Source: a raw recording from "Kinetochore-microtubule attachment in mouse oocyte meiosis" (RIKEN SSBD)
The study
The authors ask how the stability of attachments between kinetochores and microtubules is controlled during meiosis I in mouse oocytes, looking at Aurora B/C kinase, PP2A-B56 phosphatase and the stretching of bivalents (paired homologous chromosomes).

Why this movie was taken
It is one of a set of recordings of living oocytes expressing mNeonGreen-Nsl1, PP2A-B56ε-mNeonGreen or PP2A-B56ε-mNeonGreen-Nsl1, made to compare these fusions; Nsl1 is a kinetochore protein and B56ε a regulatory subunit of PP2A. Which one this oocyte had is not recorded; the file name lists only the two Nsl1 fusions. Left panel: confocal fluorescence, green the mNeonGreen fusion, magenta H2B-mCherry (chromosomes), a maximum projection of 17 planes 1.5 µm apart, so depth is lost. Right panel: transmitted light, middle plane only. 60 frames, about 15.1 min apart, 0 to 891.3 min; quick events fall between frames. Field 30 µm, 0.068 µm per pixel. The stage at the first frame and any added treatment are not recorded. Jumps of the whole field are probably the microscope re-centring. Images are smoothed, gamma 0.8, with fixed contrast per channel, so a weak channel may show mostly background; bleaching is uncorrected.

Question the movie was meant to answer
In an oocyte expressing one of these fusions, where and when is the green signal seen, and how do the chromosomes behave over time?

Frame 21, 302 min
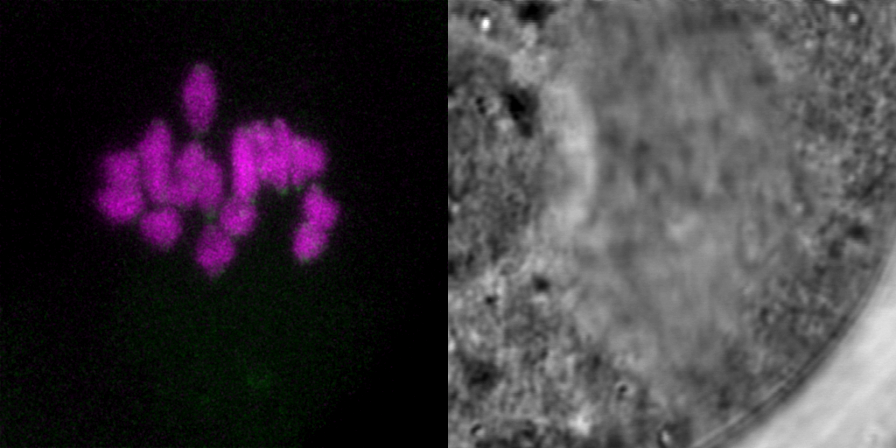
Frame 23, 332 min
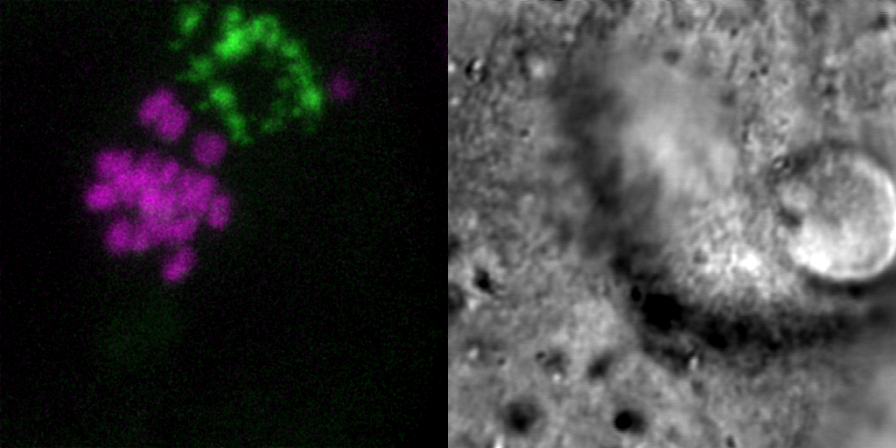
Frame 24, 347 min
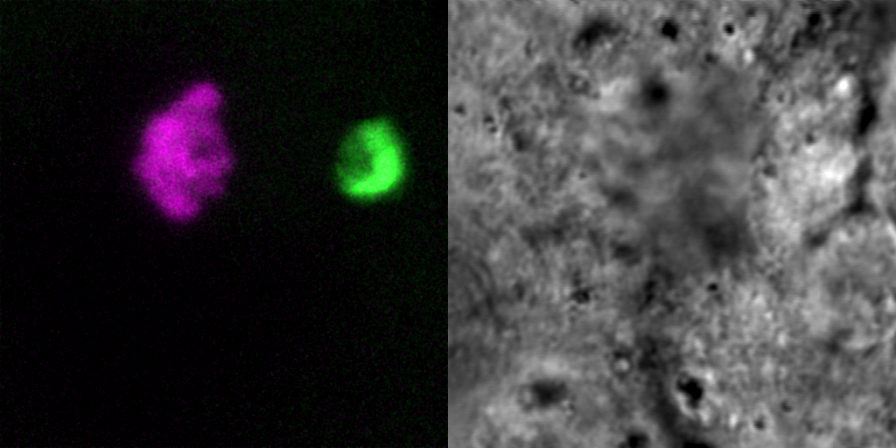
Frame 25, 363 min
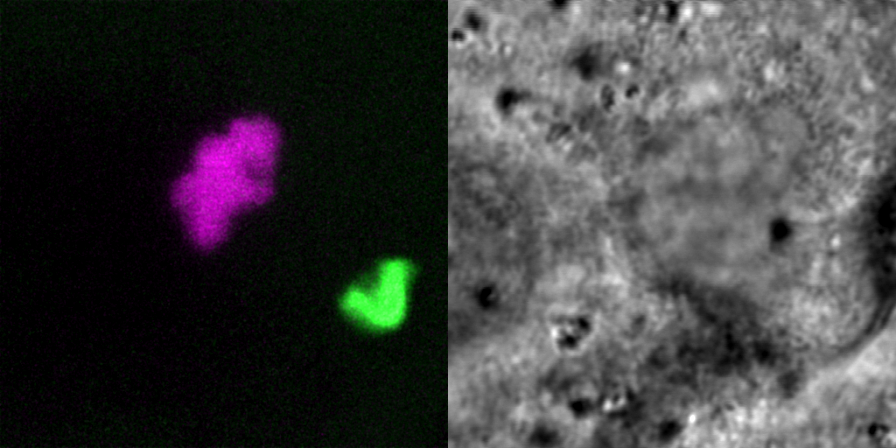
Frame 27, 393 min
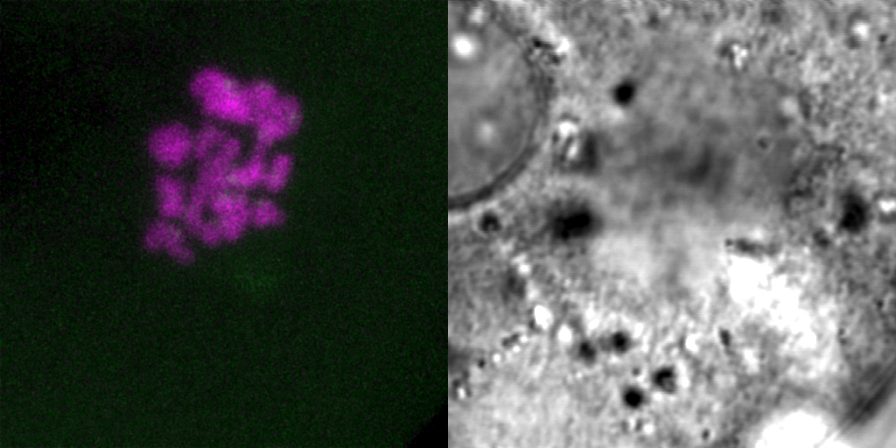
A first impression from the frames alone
The fusion moves from kinetochores into a hollow, beaded midzone-like ring that closes into a midbody-like body. Seen: at 317 min the mNeonGreen fusion is only weak foci at bivalent tips. At 332 min it forms a clumpy ring about 9 µm wide, far brighter than any kinetochore signal in the movie. By 347 min this is a shell about 5 µm across, by 363 min a V, and by 393 min at most a trace. The ring is hollow and made of separate beads, so the fusion lies at the edge of the presumed midzone, not throughout it. Established: PP2A-B56 acts with KIF4A at anaphase central spindles in other cells. Inference: the beads may be individual antiparallel microtubule bundles, or a band under the furrow cortex, loaded as Cdk1 activity falls. A reservoir this bright cannot come from the dim kinetochore pool alone, so cytoplasmic fusion is probably recruited too.

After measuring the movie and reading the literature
Tagged protein forms beaded ring, then midbody
In two of four dividing mouse egg cells, a fluorescent protein that is probably a phosphatase subunit dimmed on the chromosomes while it gathered between the two chromosome sets as an open ring of beads, which closed into a compact body and, in the one cell where it could be followed, was still there about four hours later.

First, what cannot be tested here: no movie carries a microtubule, midzone or furrow marker, the fusion in each oocyte is unrecorded, and no free-mNeonGreen control exists. The protein, bundles and midbody are inferred.

What is seen in 2 of 4 oocytes is a change of place at anaphase I. In L14 weak foci on the bivalents are followed one frame later by about 21 bright maxima on an open ring 9-11 um across, beside the retained chromosomes and towards the outer set. It becomes a body 5-6 um long within 15 min, as retained foci nearly vanish. Red in the ring follows green and is best read as bleed-through.

L5, at 5-min spacing, shows streaks one frame after separation, rods and beads on a tilted oval, then a compact body by about 355 min, while kinetochores dim. The measured foci total 191 units in L14 and 598 in L5, against about 2,400-2,900 for the ring or body. This favours an extra, probably cytoplasmic, source, though a projection gives no true balance.

Two parts of the first reading fail. The compact body is not hollow: centre/rim brightness is 1.15-1.68 in L14 frames 24-26 and 1.05-1.86 in L5 frames 72-89, against 0.63, 0.59 and 0.46 for the early rings and 0.66-0.79 for the late L5 doughnut. A separate radial fit of L5 frame 70 was flat, so that ring's hollow depends on method. And the fade at 393 min is probably loss of depth: the residue is blurred, and L5's body vanishes and returns, last seen nearly 4 h after anaphase began.

Projection cannot create a bright ring, but it can superimpose beads at different depths, fill a hollow and place cortical signal over the midzone. Display gamma was inverted; saturation and clipping remain. The 15-min spacing hides L14's onset.

L2 and L3 show no ring, but on one and two useful frames. L3 also has a green-only speck near the furrow, up to 181 units, possibly a small related pool.

L14's late, gradual kinetochore signal suggests B56epsilon; L5's gain is quicker, which weakens that argument. Mitotic PP2A-B56 acts with KIF4A at the central spindle. The nearest opened paper describes the mouse meiotic midbody with MKLP1 and PRC1, without a PP2A passage. What is left as new is the probable B56 fusion on that structure in two oocytes. The source text and Figure S5E were not readable.

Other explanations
1. Band under the furrow cortex (about 12%). For: ring shape, closes during cytokinesis. Against: starts in L5 as separate streaks and rods between the chromosomes and leaves a long-lived body. The needed overlay with the membrane cannot be run: transmitted light is one plane and fluorescence is a projection.
2. Overexpressed fusion aggregating or trapped in the bridge (about 10%). For: very bright and compact. Against: ordered onset in 2 oocytes; L3, with bright kinetochores, has only haze at frame 30 (maximum 0.036 off chromatin). The needed free-mNeonGreen control is not in the set.
3. mNeonGreen-Nsl1 alone (about 3%): possible if the construct inference is wrong.
Part-rival, not exclusive: transfer from kinetochores as the only source. Timing overlaps in L5, but the ring holds about 13-15 times (L14) or 5 times (L5) the measured foci. This favours another source; projection and display processing prevent a true balance sheet.
Bleed-through or DNA as the green ring: below 1%.
L3 counter-sign: a speck near the furrow at frames 31-35, up to 3.0 um2 and 181 units at frame 34, green only (R/G 0.02). It could be debris or a small midbody-linked pool; if the latter, the L2/L3 versus L14/L5 contrast is one of amount (about 15-fold), not presence.

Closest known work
Nearest: PMC10654508 (opened), mouse oocyte meiotic midbody: PRC1 and MKLP1 at the anaphase I midzone, then midbody, MKLP1 ring and cap, remnants at metaphase II. Same cell, timing, shape, persistence. Differs: no PP2A passage was returned.
PMC7108865 (opened): cites Bastos 2014, KIF4A-PP2A-B56 at the anaphase central spindle. Same phosphatase and place; differs: not oocytes.
PMC12357305 (opened): review proposing B56 moves from BubR1 to KIF4A at the central spindle in anaphase. Same order; general model.
PMC7072534 (opened): review of PP2A-B56 in mouse oocyte meiosis I; no midzone, central-spindle or midbody passage returned.
PMC3841192 (abstract only): ring-shaped katanin p60 between contractile ring and central spindle bundle in rat cells; similar geometry.
PMC5432312 (not opened): PP2A-B55alpha in mouse oocytes; different subunit.
Left as new: a probable B56epsilon fusion taking this path in mouse oocyte anaphase I, 2 oocytes, as discrete beads.

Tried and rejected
Hollow body throughout: rejected; the compact stage is not hollow by centre/rim brightness. Disappearance at 393 min: not supported. DNA in the ring: rejected. Frame correlation of transmitted light as a focus test: uninformative. Body mask in L5 frames 64-69, and the L5 body size and distance in frames 82 onward, included kinetochores and were not used. The chromatin-free measure gave lower L14 values at frames 24-26 (1,561, 955, 1,441) than the body mask (2,720, 2,883, 1,387): bleed-through into the blue chromatin mask may exclude part of the body, and the two should not be mixed. L2 after frame 29 follows the polar body, so its negative search in frames 30-36 is not a test. A null model for bead arrangement was not run.

